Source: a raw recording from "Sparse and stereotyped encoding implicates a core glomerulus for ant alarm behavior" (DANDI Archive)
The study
The authors image odour-evoked calcium signals in the antennal lobe, the brain's first smell centre, of living Ooceraea biroi workers, and ask how alarm pheromones are represented across glomeruli and how alike this is between individuals. Alarm pheromones, general odorants and a paraffin oil control were tested.

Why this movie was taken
It is one of many recordings, from the general odorant set, and was not chosen for what it shows. A 60-day-old female worker, expressing GCaMP6s in olfactory sensory neurons (ObirOrco-QF2, 15xQUAS-GCaMP6s; also ie1-DsRed), received 48% ethanol from 2.3 to 7.3 s. Right antennal lobe; up is lateral, right is anterior, though the picture may be rotated or mirrored. Left panel: fluorescence, brighter as calcium rises in the axons. Right panel: rise over the first two volumes, black 0% or less to white +273%; falls are not shown. Maximum projection of 8 of 33 planes, 15 µm apart (35-140 µm deep), so depths overlap. 40 volumes at about 0.83 per second, 0-47.18 s; 0.385 µm per pixel. Sideways shifts were cancelled; depth drift and bleaching were not, and movement can cause speckle, patches or bright edges at right.

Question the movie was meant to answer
Does calcium in the antennal lobe change around the ethanol stimulus, and if so where, when and for how long?

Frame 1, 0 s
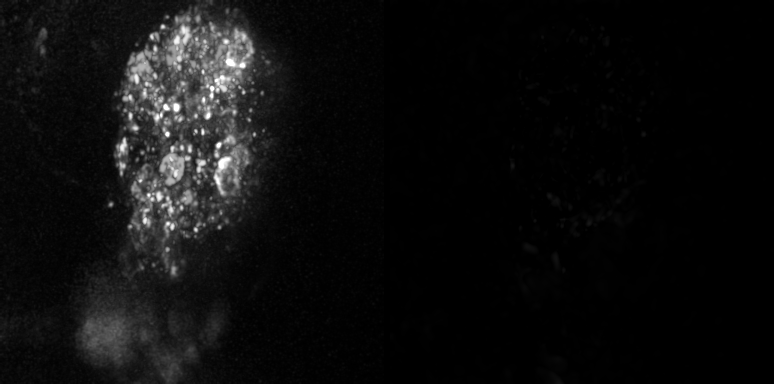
The right antennal lobe is at rest here, 2.3 s before ethanol arrives, with its olfactory sensory axons carrying only baseline GCaMP6s fluorescence. These axons come from Orco-expressing neurons in the antenna. From other work in insects, neurons expressing the same receptor usually converge on one glomerulus, where they synapse onto projection neurons and local interneurons; clonal raider ants have about 500 glomeruli. When odour opens receptor-Orco channels, spikes travel to the terminals and calcium enters through voltage-gated channels, so a brighter glomerulus reports sensory input, not the output of the lobe.

The labelled axons fill an oval neuropil packed with bright puncta, probably varicosities and terminals, perhaps with some accumulated reporter. A few rounded, glomerulus-like territories stand out, some with brighter rims, but overlapping depths blur most boundaries. Resting brightness mixes reporter amount, axon density and calcium, so the brightest spots need not be the most active. The source of the diffuse glow beyond the medial end is unclear.

The rise map is almost black, as it must be when this volume helps set its own baseline; the faint flecks are probably noise or slight movement. Ethanol will now test which glomeruli, if any, receive excitation, and for how long.

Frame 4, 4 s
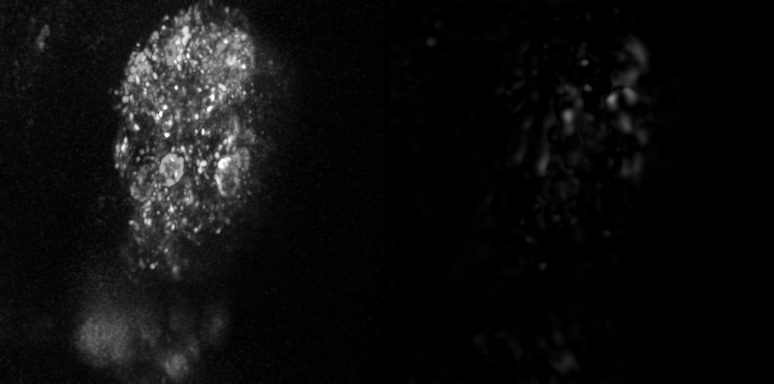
The lobe shows its first abrupt change just over a second after ethanol onset, but tissue displacement explains much of it, so a sensory response is not yet established. The rise map was nearly empty within the lobe through 2 s; patches now appear along the anterior margin of the lateral half, with streaks farther inside. Receptor-evoked calcium entry could begin this fast. However, excitation should brighten a glomerulus while leaving its structure in place. Here the bright rim of the anterolateral glomerulus disappears, a pair of central varicosities fades and neighbouring puncta are replaced by others, as if the brain had moved in depth, perhaps because the ant contracted muscles.

The large rounded glomeruli in the medial half keep their shape and show little rise, so the displacement was probably uneven or mattered less there. The glow beyond the medial end also brightened slightly before ethanol, so its faint rise now is not evidence of odour input. A real response may be hidden within the lateral patches; sustained brightening that fills whole glomeruli would support one.

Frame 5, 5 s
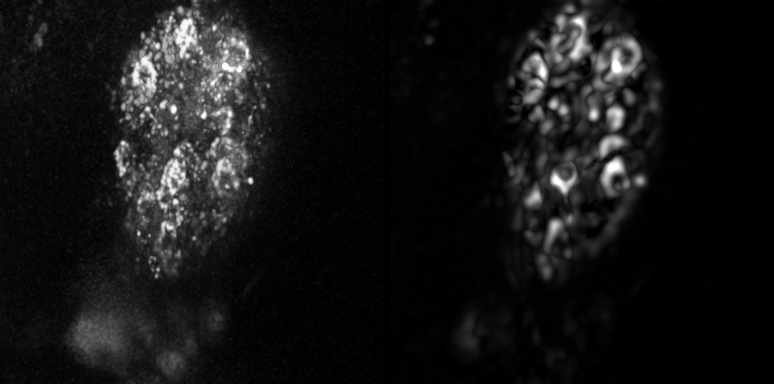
The lobe has now been displaced as a whole, 2-3 s into the ethanol pulse, and this probably accounts for most of the sudden rise. The medial glomeruli that seemed spared at 4 s are now involved: the compact central one gives way to an elongated, beaded outline, and its anterior neighbour loses its bright cap. Ring-shaped glomeruli emerge along the anterior and posterior sides of the lateral half, while many puncta between them vanish. Calcium entry alone would not exchange one set of varicosities for another, so different depths of the neuropil have probably moved into the sampled planes.

The rings and crescents in the rise map fit relocated glomerular borders. They could also hide a real response, because in bees and some other insects sensory axons end mainly in the glomerular rim, so odour input could itself light a ring. Whether ethanol provoked the movement is unknown. Brightening that lasts while the anatomy holds still, or fades after ethanol ends, would help separate these.

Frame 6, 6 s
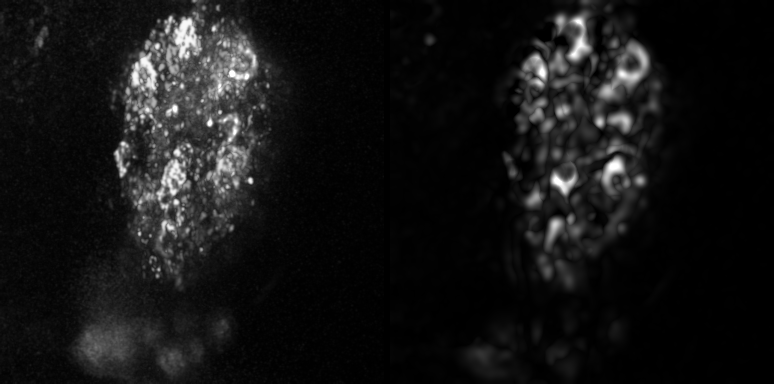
The lobe is still being deformed late in the ethanol pulse, but unevenly. In the anterolateral part, one ring-shaped glomerulus opens into a crescent, the hooked structure medial to it bends further, and the posterolateral ring fills in with varicosities. Their rises change outline too, and one anterior arc almost vanishes, as expected if depth is still shifting there. The diffuse patches beyond the medial end have moved away from the lobe, so neighbouring tissue is not moving rigidly with it; tilt or stretch, probably from muscle contraction, would explain this.

Several medial rises now hold their place and shape: the crescent on the central beaded glomerulus, the ring in its anterior neighbour and the streak nearer the medial tip. That is the first stability since the jump, but it is weak evidence for ethanol input, because tissue that stays displaced would leave equally steady rises. Sustained calcium entry could still contribute; decay after ethanol ends, with the anatomy unchanged, would favour it.

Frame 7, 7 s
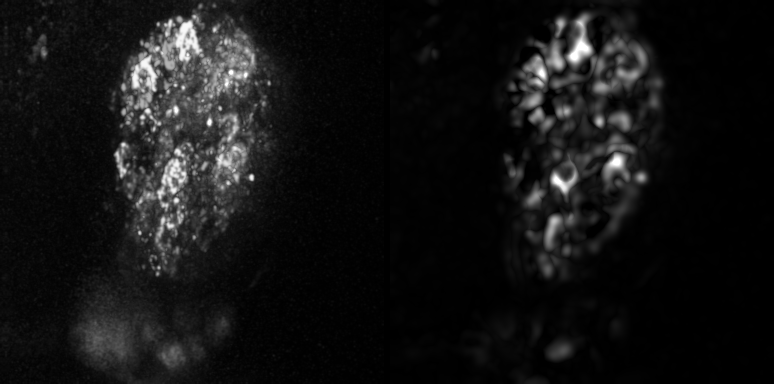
The lobe is still shifting as the ethanol pulse ends, mainly in its lateral half. The anterolateral glomerulus loses its bright crescent and becomes a loose field of varicosities, while its strong ring of rise breaks into fainter arcs. Receptor adaptation could dim an input before odour ends, but the changed outline points to depth movement. The posterolateral glomerulus opens into a ring again; the radiating wedges in its rise look like uneven motion correction, so they should not be read as separate active inputs.

Medially, the central beaded glomerulus and the streak nearer the tip keep their rises for another volume, but the ring in the anterior neighbour opens on its medial side, weakening my 6 s claim that it was stable. The two steady sites remain the better candidates for sensory input, though persistent displacement explains them equally well. Beyond the medial end, the rise has moved to a different patch, so that tissue is probably still moving too.

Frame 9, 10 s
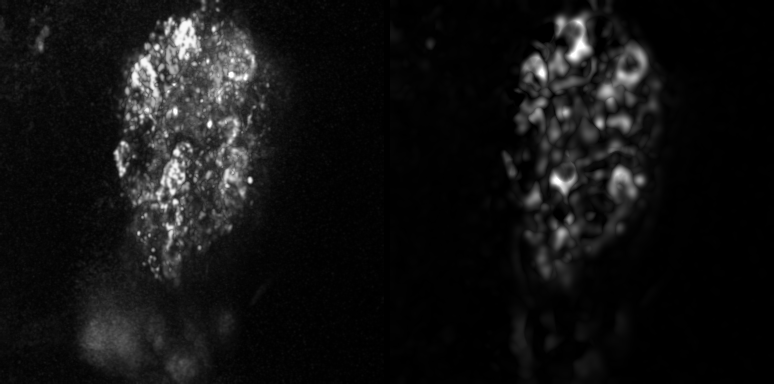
The lobe shows no general calcium decline in the first 2-3 s after ethanol ends; instead its tissue keeps shifting, little at first and more by 10 s. The anterolateral glomerulus regains its bright rim and a closed ring of rise. A response to odour offset could brighten axons now, but the returning outline fits depth movement better. The posterolateral glomerulus lengthens into an arch as its wedges of rise shrink.

Medially, the streak nearer the tip breaks into smaller spots as the varicosities there rearrange, so it is no longer a good candidate for sensory input, contrary to my 7 s note. The ring in the anterior neighbour closes at 8 s, then dims as its outline changes. Only the central crescent holds nearly steady, even as a small loop of varicosities appears at its glomerulus's lateral end. GCaMP6s decays slowly and ethanol may linger, so this persistence cannot yet separate calcium from lasting displacement.

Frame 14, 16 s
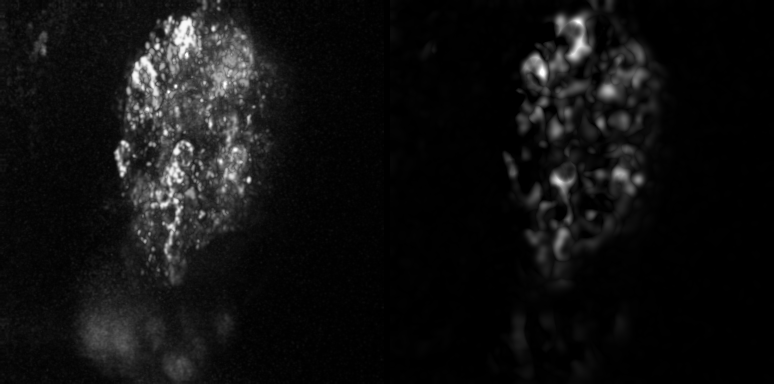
The lobe keeps switching between depth positions, but from about 13 s the rises also begin a real decline: averaged over the lobe they stay near their 8 s level until 12 s, then fall by about a third by 16 s. The anterolateral glomerulus keeps its bright rim and ring of rise until 13 s, partly loses both at 15 s, and by 16 s is a loose field of varicosities. Calcium clearance could dim the rim but would not swap one anatomy for another. In the anterior medial glomerulus, the rise strengthens at 12 s, drops at 13 s, returns as a compact spot at 15 s and drops again, changing outline each time. GCaMP6s decays too slowly for such swings, so recurrent movement, perhaps muscular pumping, fits better.

The bright patch at the lateral pole is only slightly weaker almost 9 s after ethanol ended, whereas the central crescent persists with about a third less rise than at 12 s. GCaMP6s decay alone should be largely over by now, so this persistence favours lasting displacement, although lingering ethanol could sustain input. The resting anatomy has not yet come back, so part of the decline could still be calcium clearing. The crescent also grows a medial tail as nearby varicosities rearrange, which weakens it as a candidate response.

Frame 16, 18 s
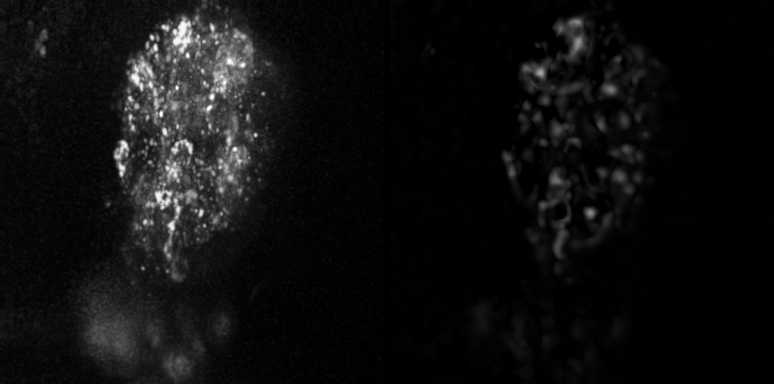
The lobe is probably moving back toward its resting depth in steps, about 11 s after ethanol ended, rather than in one jump. Averaged over the neuropil, the rises fall by about a fifth between 16 and 17 s and by a further third by 18 s. The medial half weakens from the first step, while the lateral half loses most in the second. As they fall, many varicosities are replaced: the posterolateral arch breaks into scattered puncta, and the anterolateral glomerulus regains a compact outline without regaining a strong ring of rise. A decline over several volumes is a pace that calcium clearance could also produce, so the speed does not decide the cause. The exchange of structures does, because clearance should dim axons in place.

The central crescent, until now the steadiest candidate for sensory input, shrinks to a small patch and loses its medial tail. That supports the displacement explanation, although a slow calcium decay could be hidden beneath it. The recovery is incomplete: the streak near the medial tip and the strip along the posterior margin remain, and a compact anterior medial spot even strengthens by 17 s and stays.

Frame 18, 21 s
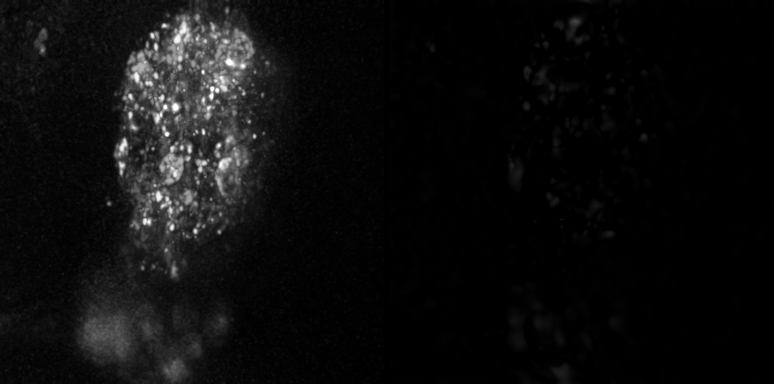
The lobe has now returned close to its resting depth, about 14 s after ethanol ended, and the rises nearly vanish with it. By 21 s the central medial glomerulus is again compact and rounded, its anterior neighbour regains a bright border, and the anterolateral glomerulus is densely filled and rimmed. These largely reverse the losses at 4-5 s, the strongest support so far that displacement produced most of the apparent response.

The return completes a graded decline that began at about 13 s. At 19 s the rises lose more than half their strength while many varicosities remain recognizable, as calcium clearance could also cause. However, the resting anatomy is restored in step with the fall, volume by volume, which fits movement better than clearance alone. The compact anterior medial spot that persisted at 18 s is gone too.

Only faint rises remain, mainly in the lateral part and posterior margin, so the axons show no widespread lasting elevation. A brief ethanol response during displacement remains possible, and decreases would not appear.

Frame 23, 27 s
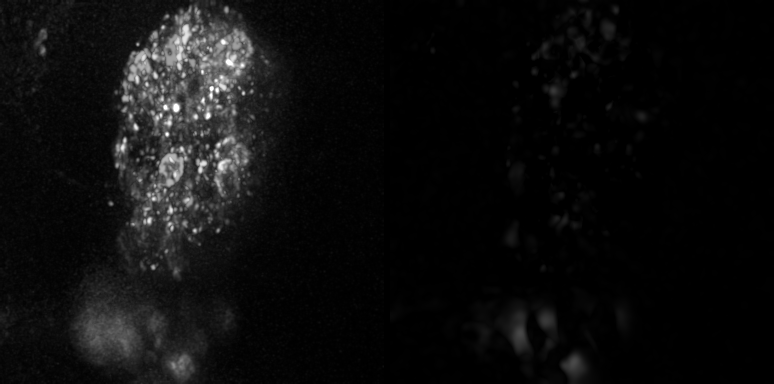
The lobe now stays near its resting depth, and its sensory axons show no sustained, lobe-wide calcium elevation 15-20 s after ethanol ended. The rises are faintest at 22-23 s, while the main glomeruli and most bright varicosities keep their places, so the return at 21 s was not another brief swing. Bleaching or a drop below baseline could still mask a small elevation.

From 24 s, weak spots of rise reappear. One in the middle of the lateral half and one beside the anterolateral glomerulus persist to 27 s, while those in the medial half rearrange. Spontaneous activity is possible, but the central medial glomerulus also changes from a filled ball to a clearer rim with dark gaps, and a rounded territory emerges in the lateral half, so slow depth drift is more likely.

Beyond the medial end, the rise shifts among diffuse patches from one volume to the next, probably because that tissue still moves while the lobe is fairly steady.

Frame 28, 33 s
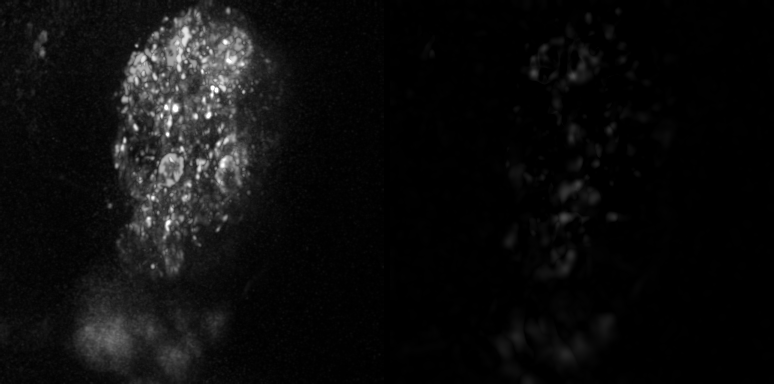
The lobe mostly holds its resting anatomy 20-26 s after ethanol ended, and its sensory axons still show no sustained, lobe-wide calcium rise. The central medial glomerulus keeps its clear rim, and most bright varicosities stay in place. Weak rises spread through the lobe at 29 s, thin out laterally, then return as specks around the lateral pole by 33 s. The spot in the middle of the lateral half, present since 24 s, persists but becomes an elongated streak and weakens by 33 s; the one beside the anterolateral glomerulus stays very faint. The persistent spot could be spontaneous receptor firing, but its changing outline fits slow depth drift at least as well.

Medial to the central glomerulus, weak rises recur from 29 s but change outline between volumes. At the medial tip, a small oval territory becomes clearer by 33 s, with a partial ring of rise on it. Sparse spontaneous input could brighten terminals, but a newly resolved outline again favours slight depth drift.

Beyond the medial end, the diffuse glow brightens at 29-30 s and largely subsides by 33 s, while the medial lobe rises persist. That tissue is therefore probably still moving partly independently, rather than reporting a delayed ethanol response.

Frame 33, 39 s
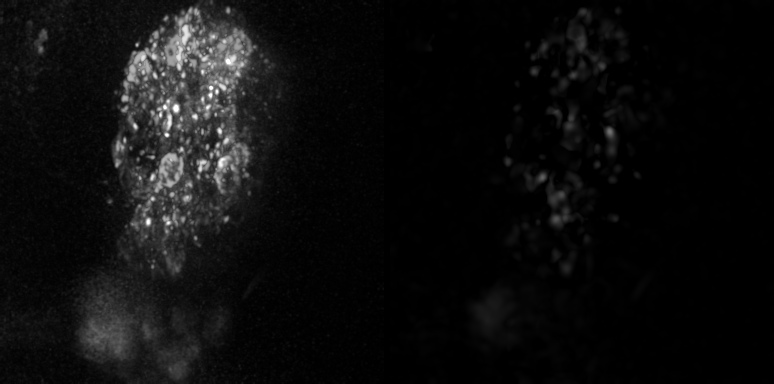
The lobe keeps making small positional shifts 27-32 s after ethanol ended, and its sensory axons still show no clear delayed response. Weak rises drop by about a third at 34-35 s, leaving mainly a few compact spots in the lateral half, then return as scattered specks at 36 s, dip, and are stronger by 39 s. In the lateral half, an elongated loop of varicosities becomes distinct at 38-39 s and a curved rise appears on it; the anterior medial glomerulus also shows a fuller, divided outline. The anatomy and rises at 39 s closely resemble those at 29 s, so the lobe has probably come back to the same depth.

A cluster just medial to the central glomerulus is almost absent at 35 s, then holds from 36 to 39 s and strengthens. Spontaneous receptor firing could do this, but the nearby varicosities also rearrange. The rise at the medial tip is lost at 34-35 s, returns at 36 s, goes again at 38 s and is back at 39 s, swings too fast for GCaMP6s decay.

Beyond the medial end, the posterior glow surges at 34-35 s while the lobe's rises wane, stays raised at 36 s as they return, and fades at 38-39 s. Its timing only partly opposes the lobe's, so a shared odour input is unlikely and independent tissue movement is more probable.

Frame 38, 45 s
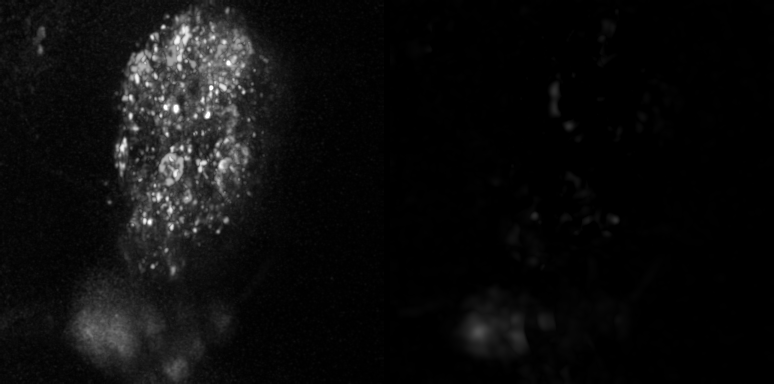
The lobe keeps slipping between neighbouring depths 33-38 s after ethanol ended, and its sensory axons show no sustained delayed response. At 40 s rises flare across the lateral pole, around the cluster medial to the central glomerulus and at the medial tip, then almost vanish by 41 s, faster than GCaMP6s would usually clear. The anatomy switches too: the elongated loop in the lateral half gives way to a bright varicosity pair at 40 s, returns at 42 s, and is replaced by the pair again at 44-45 s.

A short burst of spontaneous input at 40 s remains possible, because much of that anatomy recurs at 44-45 s with far weaker rises. However, the oval medial tip does not return, so the depth is not identical. The cluster's loss weakens it as a site of activity.

Beyond the medial end, the glow strengthens from 42 s while the lobe stays dim, again probably reflecting separate tissue movement.

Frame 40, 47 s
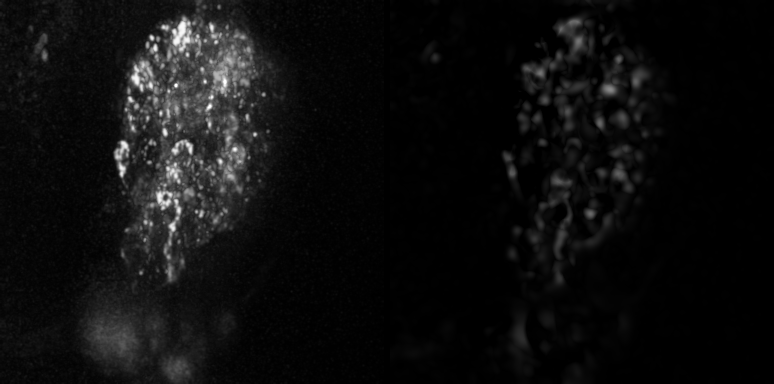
The lobe is abruptly displaced again about 40 s after ethanol ended, and rises reappear across most of its neuropil in a single volume. At 46 s the sensory axons still held their anatomy, with almost no rise. By 47 s the central medial glomerulus has been replaced by an open arch, the bright varicosity pair in the lateral half has gone, and a compact loop stands out on the posterior margin. A beaded strand, perhaps an axon bundle or a glomerular border, now runs toward the medial tip and carries a matching rise. Spontaneous firing could brighten axons but would not exchange these structures, so depth movement fits better.

Such a jump without ethanol shows that the one at 4-5 s need not have been odour-driven. The fluorescence therefore changed around the stimulus, but no calcium response can be confidently assigned to any glomerulus; a brief or weak one remains possible. The recording ends before this displacement can reverse.

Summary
Orco-expressing sensory neurons send axons from the antenna into the antennal lobe's glomeruli. Odour-driven spikes open calcium channels in their terminals, so GCaMP6s there reports sensory input. At rest (0 s), the axons filled the lobe with bright varicosities and a few distinct rounded glomeruli. From 4-5 s, 2-3 s into the ethanol pulse, strong rises appeared across most of the lobe, but many varicosities and glomerular outlines were exchanged at the same time, and gains in some places were nearly balanced by losses in others. The brain had probably moved in depth, perhaps through muscle contraction. Rises stayed strong with changing outlines until about 12 s, declined step by step from 13 s, were at half their peak by about 17 s and nearly vanished by 21 s as the resting anatomy returned. From 22 to 46 s, mostly weak, shifting rises accompanied small positional changes, including a brief flare at 40 s. At 47 s the lobe jumped again without ethanol, into an anatomy very like that at 18 s: the same central arch, posterior-margin loop and beaded medial strand, with closely similar rises.

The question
The movie answers this only partly. Fluorescence clearly changed around ethanol: rises began at 4-5 s across most of the lobe, outlasted the pulse by about 9 s and were nearly gone by 21 s (compare 0, 6, 18 and 33 s). Whether axonal calcium changed is not answered. Within this movie, the match between 18 and 47 s is the best evidence against reading these rises as calcium: nearly the same anatomy gave nearly the same map 11 and 40 s after ethanol. Other recordings agree. With paraffin oil alone, the same ant's lobe made a similar lobe-wide jump at 6 s, returned by about 29 s and jumped again from about 36 s. In another ethanol trial in this ant, rises instead built up slowly as the anatomy drifted and never cleared, so the pattern here did not repeat. Rises at 6 s were stronger than at 18 or 47 s, but the anatomy differed too, so a response could be hidden. No glomerulus can be assigned a response, and decreases were not displayed. A related study of these ants excluded trials with visible motion artefacts when counting responding glomeruli (PMC11265976).

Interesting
1. The lobe revisits similar positions (0 and 33 s; 29 and 39 s; 18 and 47 s). This could reflect recurrent contraction of head, gut or antennal muscles. The paraffin oil jump shows that ethanol is not needed, though the switch of airflow could still promote movement. I am confident of the recurrence, unsure of its cause. Filming muscles during repeated ethanol, paraffin oil and no-switch trials, with structural tracking from DsRed if it labels the lobe, would test this.

2. A beaded strand runs toward the medial tip at 18 and 47 s. It could be an incoming axon bundle or aligned glomerular borders. I am confident it is a real structure, unsure which. A finely spaced stack with synaptic and glial staining would tell.

3. The diffuse tissue beyond the medial end often brightens out of step with the lobe, notably at 34-35 s. Its patches shift by up to about 3 µm between volumes while the aligned lobe stays still, so independent movement is likely, though out-of-focus labelled cells with their own activity are possible. Deeper imaging, with a calcium-insensitive label as a movement control, would separate these.

